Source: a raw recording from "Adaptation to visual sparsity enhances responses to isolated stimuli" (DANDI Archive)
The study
The authors image genetically targeted neurons of the motion-vision pathways in the optic lobe of living, head-fixed Drosophila viewing light and dark patterns, and ask how these neurons adapt to stimulus sparsity, i.e. whether contrast changes are rare and isolated or dense.

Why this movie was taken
It is one recording of many, covering ON- and OFF-pathway cell types in different flies; it was not chosen for what it shows and may be uneventful. Tm1 neurons (OFF-pathway medulla cells) express GCaMP6f (brighter = more calcium) in a 2-7-day-old female (R41G07AD, R74G01DBD, UAS-GC6f). Single plane. Top: fluorescence, background-subtracted. Bottom: difference from each pixel's median in this clip (grey none, white brighter, black dimmer). First minute of a 15 min recording; 195 frames, each averaging 4 raw frames, about 0.31 s apart at the stated 13 frames/s (the file also carries a conflicting rate of 3). Stimulus identity and times are not recorded; scale unknown. Alignment jumps were undone in 146 raw frames; remaining whole-image jumps or paired black/white edges may be motion, faint stripes stray stimulus light, speckle photon noise. Bleaching is not corrected. The picture may be rotated or mirrored.

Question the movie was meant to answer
Does Tm1 calcium change during visual stimulation, and if so where, when and in which direction?

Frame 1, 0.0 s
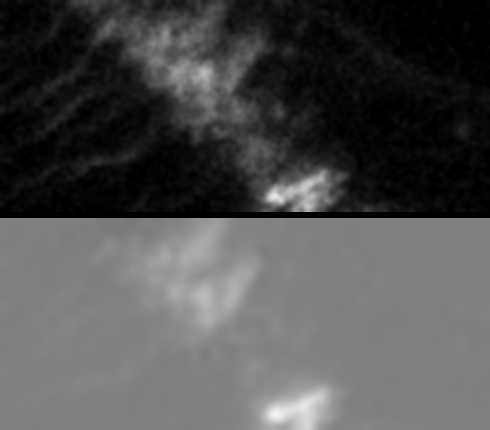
Tm1 neurons carry OFF signals, responses to local darkening, across the fly's medulla. In other work, each Tm1 takes input mainly from lamina cell L2, depolarizes when its patch of the visual field darkens, and sends a cholinergic axon to the lobula, where it excites the motion-detecting T5 dendrites. Each column has its own Tm1, so the array forms a map of visual space, and GCaMP6f reports calcium entering as the cells depolarize. The experiment asks whether these responses depend on how rare or dense the contrast changes are.

The cells are already unevenly active in this first frame. The oblique band of overlapping arbors is probably one synaptic layer, medulla or lobula, and the faint parallel fibres entering from one side are probably Tm1 neurites or axons. Calcium stands well above the clip median in a compact cluster at one end of the band and more weakly in column-like strips toward the other, while the arbors between fluoresce but sit near their median. Bleaching should raise early signal roughly in proportion to brightness, so this patchiness suggests local activity, perhaps columns viewing a recent darkening. With stimulus timing unknown, and tissue movement still possible, one frame cannot settle that.

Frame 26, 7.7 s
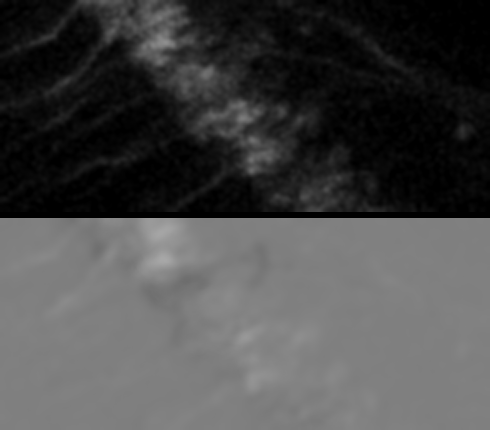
Tm1 calcium rose across many columns at once from 4.6 s, peaked around 4.9-5.2 s and had largely fallen by 6.2 s, probably because a large part of the visual field darkened briefly. The lower and lowest arbors rose most, to four or five times their resting signal, the upper ones less and the middle and upper-middle ones least. A neurite leading into one of the strongest arbors brightened with it while several neighbouring fibres barely changed, so uniform stray light or bleaching cannot explain the rise. This also supports reading those fibres as Tm1 processes.

A second bout followed within a second and recruited fewer columns. The uppermost arbors and their neurites peaked near 6.8 s and the lower arbor with its neurite at 7.1 s, while the lowest arbor hardly took part. By 7.7 s most arbors were close to rest. Falls this quick suit a transient depolarization followed by calcium clearance and GCaMP6f's own decay.

Before these bouts, the early excess fell steeply over the first 0.9 s with the arbors almost in place, which suits calcium draining away, although the first frame is blurred and movement may add to it. The lowest cluster then flickered up again briefly near 1.2 and 3.4 s while the middle arbor stayed moderately active.

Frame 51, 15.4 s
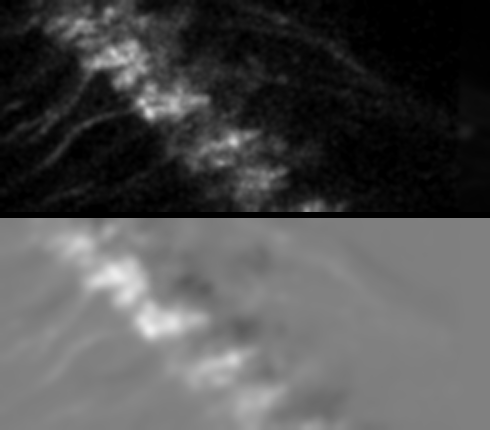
Tm1 columns went through a run of brief bouts, each with a different mix of columns, probably as darkenings reached different parts of the visual field. At 8.6 s the uppermost arbors and the neurites joining them brightened sharply and the lower arbor rose with its own neurite, while the upper-middle and middle arbors changed little. By 10.2 s the whole array was near rest. At 10.8 s the upper and upper-middle arbors rose, and at 11.4 s the activity was shared by every column down to the lowest.

Two more bouts, at about 13.5 and 15.4 s, were strongest in the upper arbors and weaker in the middle and lower ones, with calcium falling nearly to rest at 14.5 s between them. Repeated recovery within about a second suggests that each bout was a fresh depolarization and that calcium did not build up.

From 12.6 s the tissue appears displaced by about half a column, so the paired bright and dark patches beside each column largely report that displacement, not excitation beside inhibition. The arbors keep their fine texture once matched across the jump, so the plane stayed much the same and the rises are mostly calcium.

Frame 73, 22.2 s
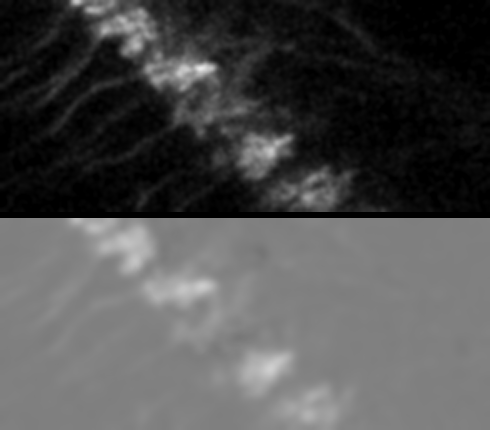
Tm1 columns depolarized together in separate, brief episodes, and each episode recruited a different mix of columns. Calcium fell across the array by 16.3-16.6 s, rose again at 17.2-17.5 s, then stayed low from 18.8 to 20.9 s before rising once more at 21.8-22.2 s. At 17.5 s the middle arbor rose strongly along with the upper ones, and the upper-middle arbor faded last. In the later episode the uppermost arbors peaked first, at 21.8 s, and the lower and lowest ones at 22.2 s. With arbors matched by order and shape, the middle arbor stayed comparatively dim at 22.2 s while the columns on both sides of it brightened. Probably the darkening pattern differed in space between episodes.

The pulse at 17.5 s occurred with the arbors in nearly the same place before and after, so movement does not explain it. Full recovery within about a second suggests calcium entry tracks brief inputs without accumulating. By 21.8 s the tissue was back at its usual position, so the paired dark patches disappeared. Its arbor texture matched that seen before the return, which makes a plane change an unlikely cause of the rise.

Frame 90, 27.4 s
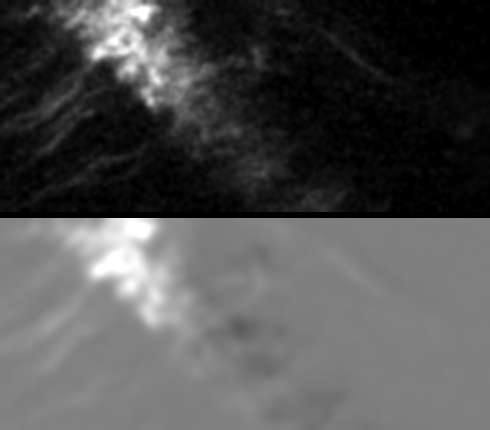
Tm1 activity went from shared, to a single column, to a strong local wave at the upper end, as expected if each cell follows its own patch of the visual field. The shared calcium rise at 22.2 s had largely gone by 23.1 s, and at 24.0-24.6 s the arbors sat near their median. At 25.5-25.8 s one upper-middle arbor brightened, mainly at its side away from the incoming neurites, while its neighbours, in almost the same position, stayed quiet. Movement would hardly pick out one arbor, so this is probably a small darkening seen by one or a few columns.

Calcium then rose first at the uppermost edge of the layer and in the neurites beside it, at 27.1 s, and 0.3 s later had reached several upper arbors, by far the strongest response so far. The middle, lower and lowest arbors were still at rest. Probably a darkening has entered the part of the field viewed by the upper columns and has covered or reached only those. The tissue appears displaced again from 26.5 s, which makes the dark patches beside the lower arbors; matched arbor by arbor, the lower ones are unchanged, so they were neither inhibited nor hidden by the shift.

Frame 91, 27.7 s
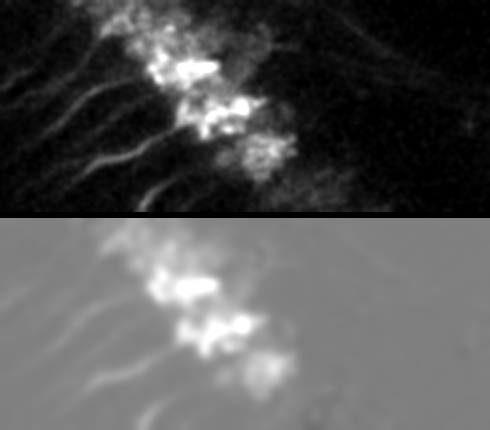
Tm1 excitation has moved on from the uppermost columns to the upper-middle, middle and lower ones within 0.3 s, probably because a dark edge or object is crossing the visual field. The middle and lower arbors went from rest to three or four times above it, while the uppermost arbors, which led at 27.1-27.4 s, have already lost half or more of their excess. The lowest arbor has barely begun to rise, as if the stimulus had not yet reached its patch.

The neurite feeding the middle arbor stands out along its length, as does one below it, which supports depolarization of those cells. The tissue has returned to its usual position in this step, but the order holds when each arbor is followed through the jump, so displacement did not create it. A large darkening arriving everywhere at once would not leave the two ends of the array so far out of step. Separate darkenings timed in sequence would look the same.

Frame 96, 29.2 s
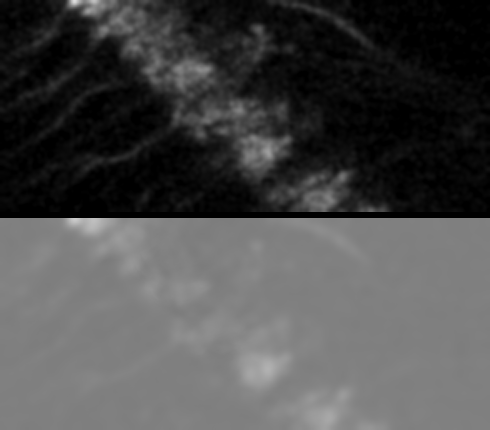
Tm1 excitation finished its passage along the array, reaching the lower and lowest arbors at 28.0 s and the clump at the far edge of view at 28.3 s. From the uppermost columns to that edge it took about 0.9 s, which fits a dark edge or object crossing neighbouring patches of the visual field in order.

The columns it had passed did not simply decay. The upper-middle arbor brightened again at 28.3 s as the lower one fell, and the middle arbor rebounded at 28.6 s before fading. Clearance and GCaMP6f decay alone cannot produce such opposite changes, so these columns probably received a second brief darkening, again upper-middle before middle.

By 29.2 s the upper-middle and middle arbors keep only a small excess, and the neurite feeding the middle arbor has faded since 27.7 s, which supports a real fall in calcium. The lower and lowest arbors remain modestly above median. The uppermost arbors have brightened once more, and the long fibre beyond the layer with them. That fibre may therefore be a Tm1 process carrying calcium, perhaps an axon leaving the layer.

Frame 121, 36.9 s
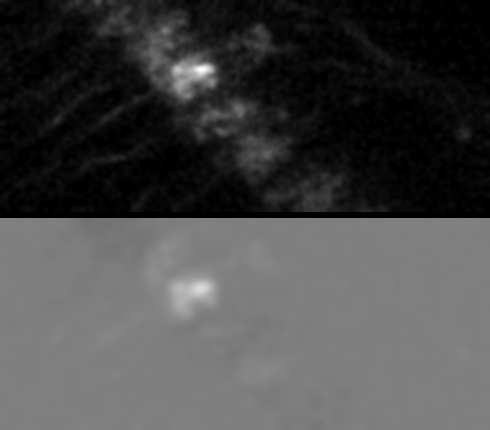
Tm1 activity has narrowed from a modest excess across many columns to one strongly active upper-middle column, probably because a small darkening reached the patch of visual field it views. Calcium had fallen across most of the array by 30.5 s. A brief, weak rise shared by the upper, middle and lower arbors came at 30.8-31.4 s, and from 31.7 to 33.2 s the columns stayed low, so they received little drive or had recovered from it.

At 34.5 s a modest excess appeared between the upper-middle and middle arbors and had largely gone by 35.7 s. At 36.0-36.3 s the arbors just above the upper-middle one rose weakly.

By 36.9 s the upper-middle arbor is far above its median, most intensely on its side away from the incoming neurites, as at 25.5 s. A neurite pointing into it is slightly brighter, while the middle arbor stays near median and a lower one rises only faintly. The surrounding tissue resembles that at 33.2 s, when this arbor was dim, so focus alone is a poor explanation. The bright subregion may hold more of the calcium entry, belong to a separate cell, or simply have more arbor in this plane.

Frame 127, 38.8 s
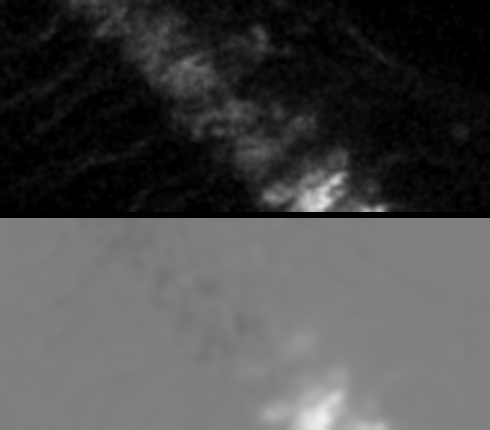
Tm1 activity passed from the upper-middle and middle columns to the lowest ones, in separate brief bouts, probably because small darkenings reached different patches of the visual field. The upper-middle arbor lost much of its calcium by 37.2 s, then rose again at 37.5 s together with the middle arbor, while the lower ones barely changed. Both had largely faded by 37.8 s, and at 38.2 s the array sat near its median.

Between 38.5 and 38.8 s the lowest arbor and its flanking clumps brightened strongly, and a weaker patch appeared beyond the arbor above them, while the upper columns stayed at or slightly below median. The arbors kept nearly the same positions, so movement alone cannot explain so large and local a rise, though a plane change may contribute to the weaker patch. The quiet gap before it argues against one dark edge sweeping smoothly across these columns. The faint dimming above could be a slight plane change; it is not good evidence for inhibition.

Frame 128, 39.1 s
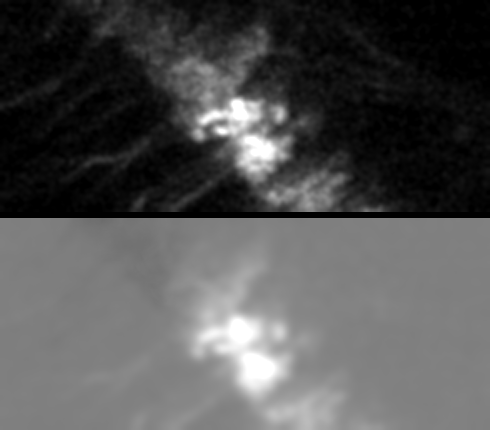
Two neighbouring Tm1 columns, the middle and lower ones, have just taken in a large amount of calcium, probably because a darkening reached adjoining patches of the visual field. Within 0.3 s both arbors went from near their median to the brightest in the field while staying in almost the same place. The neurite leading into the lower arbor now stands out, and one toward the middle arbor is slightly brighter, which favours depolarization of the cells over a focus change. Calcium is concentrated in compact clumps within the arbors, perhaps synaptic swellings, though unevenly sampled branches would look similar.

The lowest arbor has begun to lose calcium but keeps most of its excess, so its drive was probably brief. The upper-middle arbor rises weakly, mainly on the side toward the active columns, and the uppermost arbors are still at rest. The lowest-to-middle order could reflect a dark edge moving opposite to the one suggested at 27.1-28.3 s, or separate darkenings; one step cannot distinguish them.

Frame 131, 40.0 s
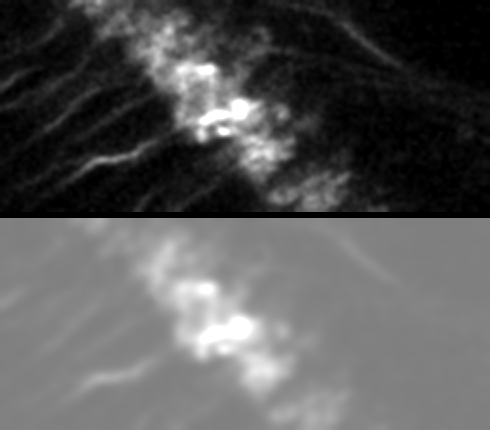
Tm1 activity moved along the array from the lowest columns to the uppermost in about a second, the reverse of the order at 27.1-28.3 s and at a similar pace, which favours a dark edge or object crossing the visual field in the other direction, though separately timed darkenings remain possible. After the lowest and then the lower and middle arbors had peaked, the upper-middle and upper ones rose sharply at 39.4 s as the lower one fell. By 39.7 s the excess had reached the uppermost arbors, and neurites entering that part of the layer had brightened. In other work, T5 uses such ordered timing between neighbouring columns to compute motion direction.

The middle arbor dimmed at 39.7 s, then brightened again at 40.0 s with the upper-middle one, while the uppermost faded. The middle arbor's neurite dimmed and brightened with it, so those cells were probably driven a second time. The long fibre beyond the layer brightened just after the uppermost arbors, which fits a process carrying their calcium, perhaps an axon leaving the layer, or that of a cell just beyond them.

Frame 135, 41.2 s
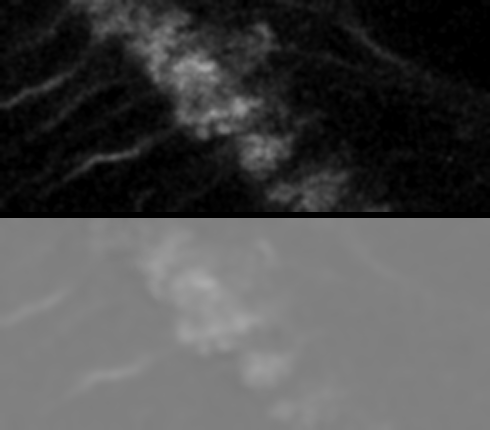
Tm1 columns recovered together after one last rise in the uppermost cells, probably because the darkenings stopped and calcium was cleared faster than it entered. At 40.3 s the upper arbors brightened while the middle and lower ones had begun to fall, so activity again shifted toward the upper end. This repeats, more weakly, the order seen up to 39.7 s, and supports a second dark edge following the first across the field in the same direction.

From 40.6 s the fall became general, and by 41.2 s the arbors keep only a mild excess. Their outlines stay recognizable in nearly the same places, so most of this is a real loss of calcium, at a pace that suits clearance plus GCaMP6f decay. The middle arbor's neurite stayed bright through 40.6 s while the arbor was already dimming, and still stands out; calcium may decay more slowly there, or focus may differ.

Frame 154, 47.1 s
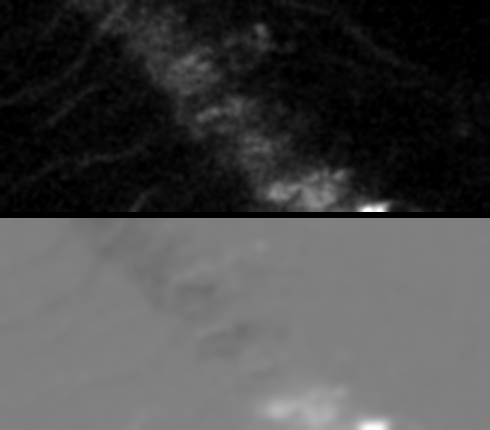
Tm1 calcium drained from the array, the upper and lower columns had small renewed bouts, and after about 3 s of near rest calcium rose sharply in the lowest columns only, probably because a small darkening reached the visual field they view. The uppermost arbors were almost back to rest by 41.8 s, before the middle one. They then rose weakly again at 42.2-43.1 s, so this late excess was probably fresh drive, not slow clearance. By 44.3 s most arbors sat at or slightly below median. Because the median includes active periods, that dimming probably marks a resting level, with some bleaching or focus change, rather than inhibition.

At 45.2 s one neurite toward the upper arbors brightened without them, so its active arbor may lie out of plane, or the fibre drifted into focus.

By 47.1 s the lowest arbor and a still brighter clump at the edge of view, probably a neighbouring column, had risen strongly in nearly their earlier positions, while the arbor above them dimmed slightly. So local a rise favours calcium entry over movement. The same end led the sequence at 38.8 s, but no spread is visible yet.

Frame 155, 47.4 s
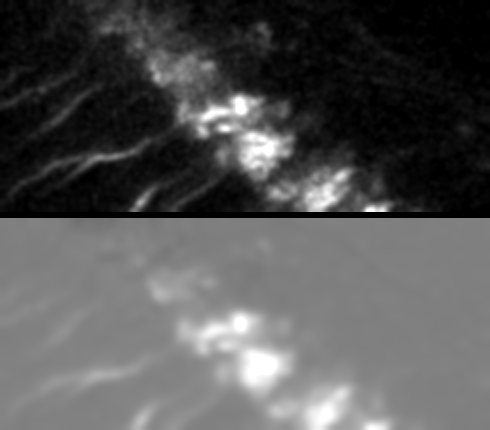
Tm1 excitation has spread from the lowest columns to the lower and middle ones within 0.3 s, repeating the order seen at 38.8-39.1 s. This strengthens the case for a dark edge or object crossing neighbouring patches of the visual field, though repeated, separately timed darkenings would look the same. Both newly active arbors went from near or slightly below their median to very bright, while the upper-middle arbor rose only mildly and the uppermost hardly at all, as if the stimulus had barely reached them. Unlike last time, the lowest arbor kept gaining calcium, so activity now overlaps across columns, as a faster-moving edge would produce at this sampling.

The neurites leading into the middle and lower arbors brightened along their length, which suggests that calcium rose in the processes too. The long fibre beyond the layer stayed dim along with the uppermost arbors. The arbors are recognizable in nearly the same places, so a focus change hardly explains a rise of this size and graded pattern.

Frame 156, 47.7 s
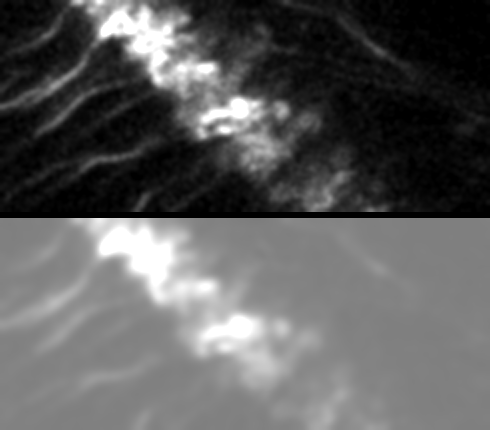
Tm1 excitation has swept on to the upper-middle and uppermost columns, completing the same lowest-to-uppermost order as at 38.5-39.7 s but in about half the time, roughly 0.5 s instead of 1 s. A repeated order makes coincidental, unrelated darkenings less likely and favours a dark edge or object crossing the visual field in the same direction, now probably moving faster, though a repeated sequence of local darkenings would look the same.

The uppermost arbors went from near median to the strongest excess in the array, and neurites running toward them brightened too, which supports calcium entry into those cells. The lower and lowest arbors lost half or more of their excess in 0.3 s, while the middle arbor stayed bright in the same fine pattern, so its drive probably lasted longer or was renewed, even as its neurite dimmed somewhat. The long fibre beyond the layer brightened together with the uppermost arbors, again as if it carried calcium from cells at that end.

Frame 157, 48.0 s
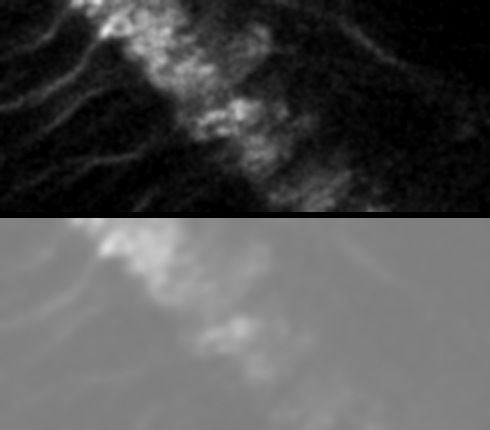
Tm1 columns are losing calcium together just after the sweep reached the uppermost cells, probably because the darkening has moved past most of the patches they view. The uppermost arbors, very bright 0.3 s ago, keep about half of their excess, strongest toward the end where excitation arrived last, and the upper-middle arbor keeps less. The middle arbor has dimmed sharply but keeps the same fine pattern in nearly the same place, so this is mostly a real fall in calcium. The lower and lowest arbors, driven first, keep only a mild excess.

Neurites on the input side have faded too. A drop this fast suits brief calcium entry followed by clearance, near the limit of GCaMP6f's own decay. Unlike at 40.0 s, the middle arbor shows no second rise. A clump on the far side of the upper-middle arbor brightened slightly, but a small plane shift could account for that.

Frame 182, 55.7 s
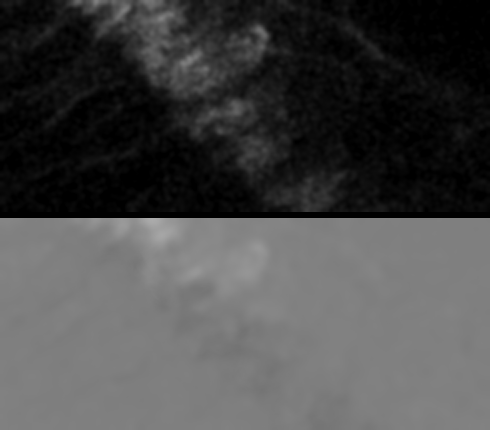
Tm1 calcium rose again after the sweep, then narrowed to a single column before most of the array came to rest, probably as later darkenings reached fewer patches of the visual field. At 49.2-49.5 s the uppermost arbors and the neurite entering them were brighter than at 48.0 s, so those cells were probably driven again. By 50.5 s the excess was in the upper-middle and middle arbors as well, and the middle arbor's neurite had brightened even before its arbor, by 49.8 s. This slow spread stayed in the upper half of the array and a lower arbor was modestly active near 49.2-49.5 s, so separately timed darkenings fit better than another full sweep.

At 51.7 s the array sat near its median. A weak bout in the upper and upper-middle arbors at 52.3-52.6 s gave way to the middle arbor, which stood out alone at 53.2 s and more weakly at 54.5 s, with its neighbours in similar positions, which argues against movement. Its neurite stayed faint, so the input may have been weaker or the neurite out of plane.

By 55.7 s that arbor had recovered. The mild excess in the upper arbors lies beside dark patches, so displacement probably contributes.

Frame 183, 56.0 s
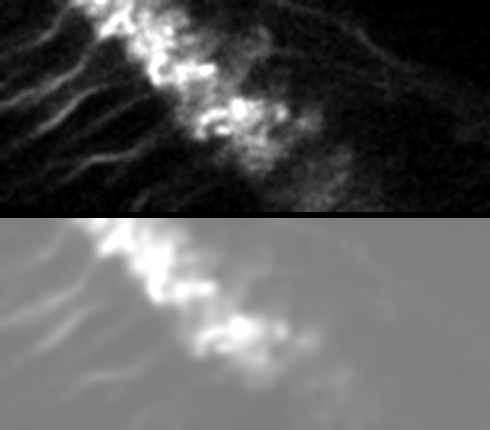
Tm1 columns from the uppermost to the middle of the array took in a large amount of calcium within 0.3 s, going from near or mildly above median to very bright. The lower arbor rose less and the lowest only slightly, so drive was graded along the map and has probably not yet reached that end in full. The same end led at 27.1-27.7 s, so a dark edge or object entering from the patches viewed by the uppermost columns, and moving too fast for this sampling to resolve, would explain the gradient. A darkening covering much of the field, but weaker toward the lowest columns, would look similar in this one step.

At least four input-side neurites brightened with their arbors, which suggests that several cells depolarized. A clump on the far side of the upper-middle arbor barely changed and the arbors stayed in place, so focus alone is a poor explanation. Unlike the sweeps at 38.8 and 47.1 s, the lowest columns did not lead.

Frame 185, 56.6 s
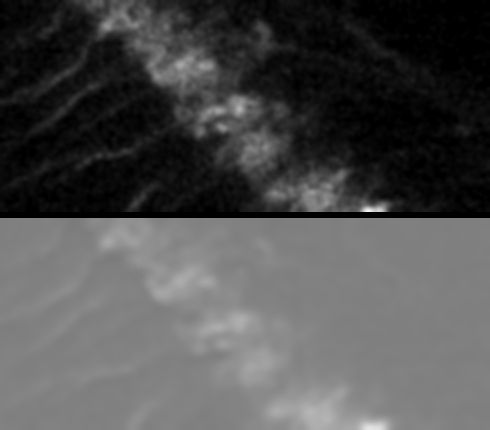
Tm1 excitation swept from the uppermost columns to the lowest within about 0.3 s, the reverse of the order seen at 38.8 and 47.1 s and the same as at 27.1-28.3 s but faster, so a dark edge or object probably crossed the visual field in that direction. The upper arbors lost most of their excess by 56.3 s while the middle arbor stayed very bright and the lower and lowest ones rose sharply. By 56.6 s all of these had fallen to a mild excess, leaving the clump at the edge of view, among the leaders at 47.1 s, as the brightest and last.

Neurites followed the same order, fading toward the upper arbors as one near the lowest columns brightened at 56.3 s. The arbors kept their places, so movement does not account for the shift of activity. In other work, Tm1 responds regardless of direction, and T5 extracts it from such timing.

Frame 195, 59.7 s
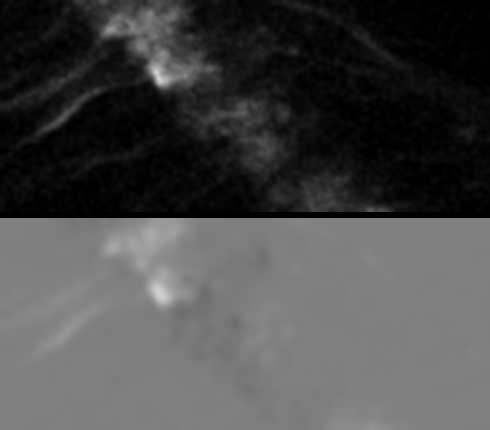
Tm1 columns returned to brief, differently distributed bouts after the sweep, ending with activity confined to the upper end of the array, probably as separate darkenings reached different patches of the visual field. At 56.9 s the far side of the upper-middle arbor and its neurite rose again together with the uppermost arbors. By 57.5 s these had fallen, while the lower and lowest arbors stayed modestly active. At 58.2 s the upper, middle and lower arbors and several of their neurites brightened together while the lowest stayed modest, and by 59.1 s the array sat near its median.

By 59.7 s the upper arbors are active and the upper-middle one is brightest at its input-facing corner, where a clearly brightened neurite enters, so calcium probably rose in that cell. The far side of the same arbor, and the different neurite that brightened with it at 36.9 and 56.9 s, are at rest. The two sides therefore probably belong to two neighbouring Tm1 cells. The middle arbors' texture is less distinct here, so a small plane change may contribute to the faint dimming below.

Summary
Tm1 cells form a column-by-column map of visual space. In other work they respond to dark but not bright bars [PMC8371135] and, as cholinergic columnar inputs, help T5 compute motion [PMC6338461]. Here GCaMP6f shows that neighbouring columns were active in brief, separate bouts. Calcium rose across many columns at 4.6-5.5, 11.4, 15.4, 17.5 and 22.2 s. At 25.5, 36.9 and 53.2 s it rose mainly in one arbor. Between these bouts, as at 24.0-24.6, 38.2 and 51.7 s, most arbors sat near their median.

Four times the excitation ran along the array in order: from the uppermost columns to the lowest at 27.1-28.3 s, from the lowest to the uppermost at 38.5-39.7 and 47.1-47.7 s, and from uppermost to lowest again at 56.0-56.3 s. The first two passages took about 0.9-1.0 s, the last two about 0.3-0.6 s. Dark edges or objects crossing the visual field in opposite directions, at a slower and then a faster speed, would explain this, with each cell reporting only its own patch. Calcium often fell within about a second, so these inputs were probably short and clearance kept pace. By 59.7 s only the upper columns were clearly active. Displacement between 12.6 and 27.4 s confuses difference from the median but, with arbors matched across the jumps, does not create the events. Small focus shifts remain possible, so amplitudes are approximate.

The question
This movie answers partly. Tm1 calcium clearly changes: it rises repeatedly in the layer's arbors and in neurites entering them, then returns toward the median. The best evidence is the single-column rise at 36.9 s and the four sweeps, because arbors changed in order and neurites changed with them. The reliable responses are increases; dimming below median follows displacement, focus or the active baseline and does not show inhibition. Without stimulus times, the movie cannot show that vision caused these events, that darkening was the trigger, or how sparsity mattered. The first minute from another Tm1 fly shows no obvious sweeps at these times, so it gives no independent stimulus clock.

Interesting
1. The long fibre beyond the layer brightened with the uppermost arbors, as at 39.7-40.0 and 47.7 s. It is probably a Tm1 process carrying calcium, perhaps an axon leaving the layer, rather than a marker of focus. My confidence is moderate, since the joining point is out of view. Tracing a sparsely labelled cell through a volume, with a calcium-insensitive reference, would test it.

2. The upper-middle arbor was brightest on its far side at 25.5 and 36.9 s, but only at its input-facing corner at 59.7 s, and each side varied with its own neurite. It probably contains two neighbouring Tm1 cells. My confidence is fairly high. Sparse labelling, with small dark spots mapped to each side, would confirm it.

3. After both slower sweeps a weaker second wave followed in the same direction: upper-middle then middle at 28.3-28.6 s, and middle then upper at 40.0-40.3 s. A second dark edge would explain it better than slow clearance, and the middle arbor's neurite, still bright at 40.6 s as its arbor dimmed, may clear calcium more slowly. My confidence is low to moderate. Single edges of known timing and speed, with faster imaging or voltage imaging, would separate renewed input from clearance.

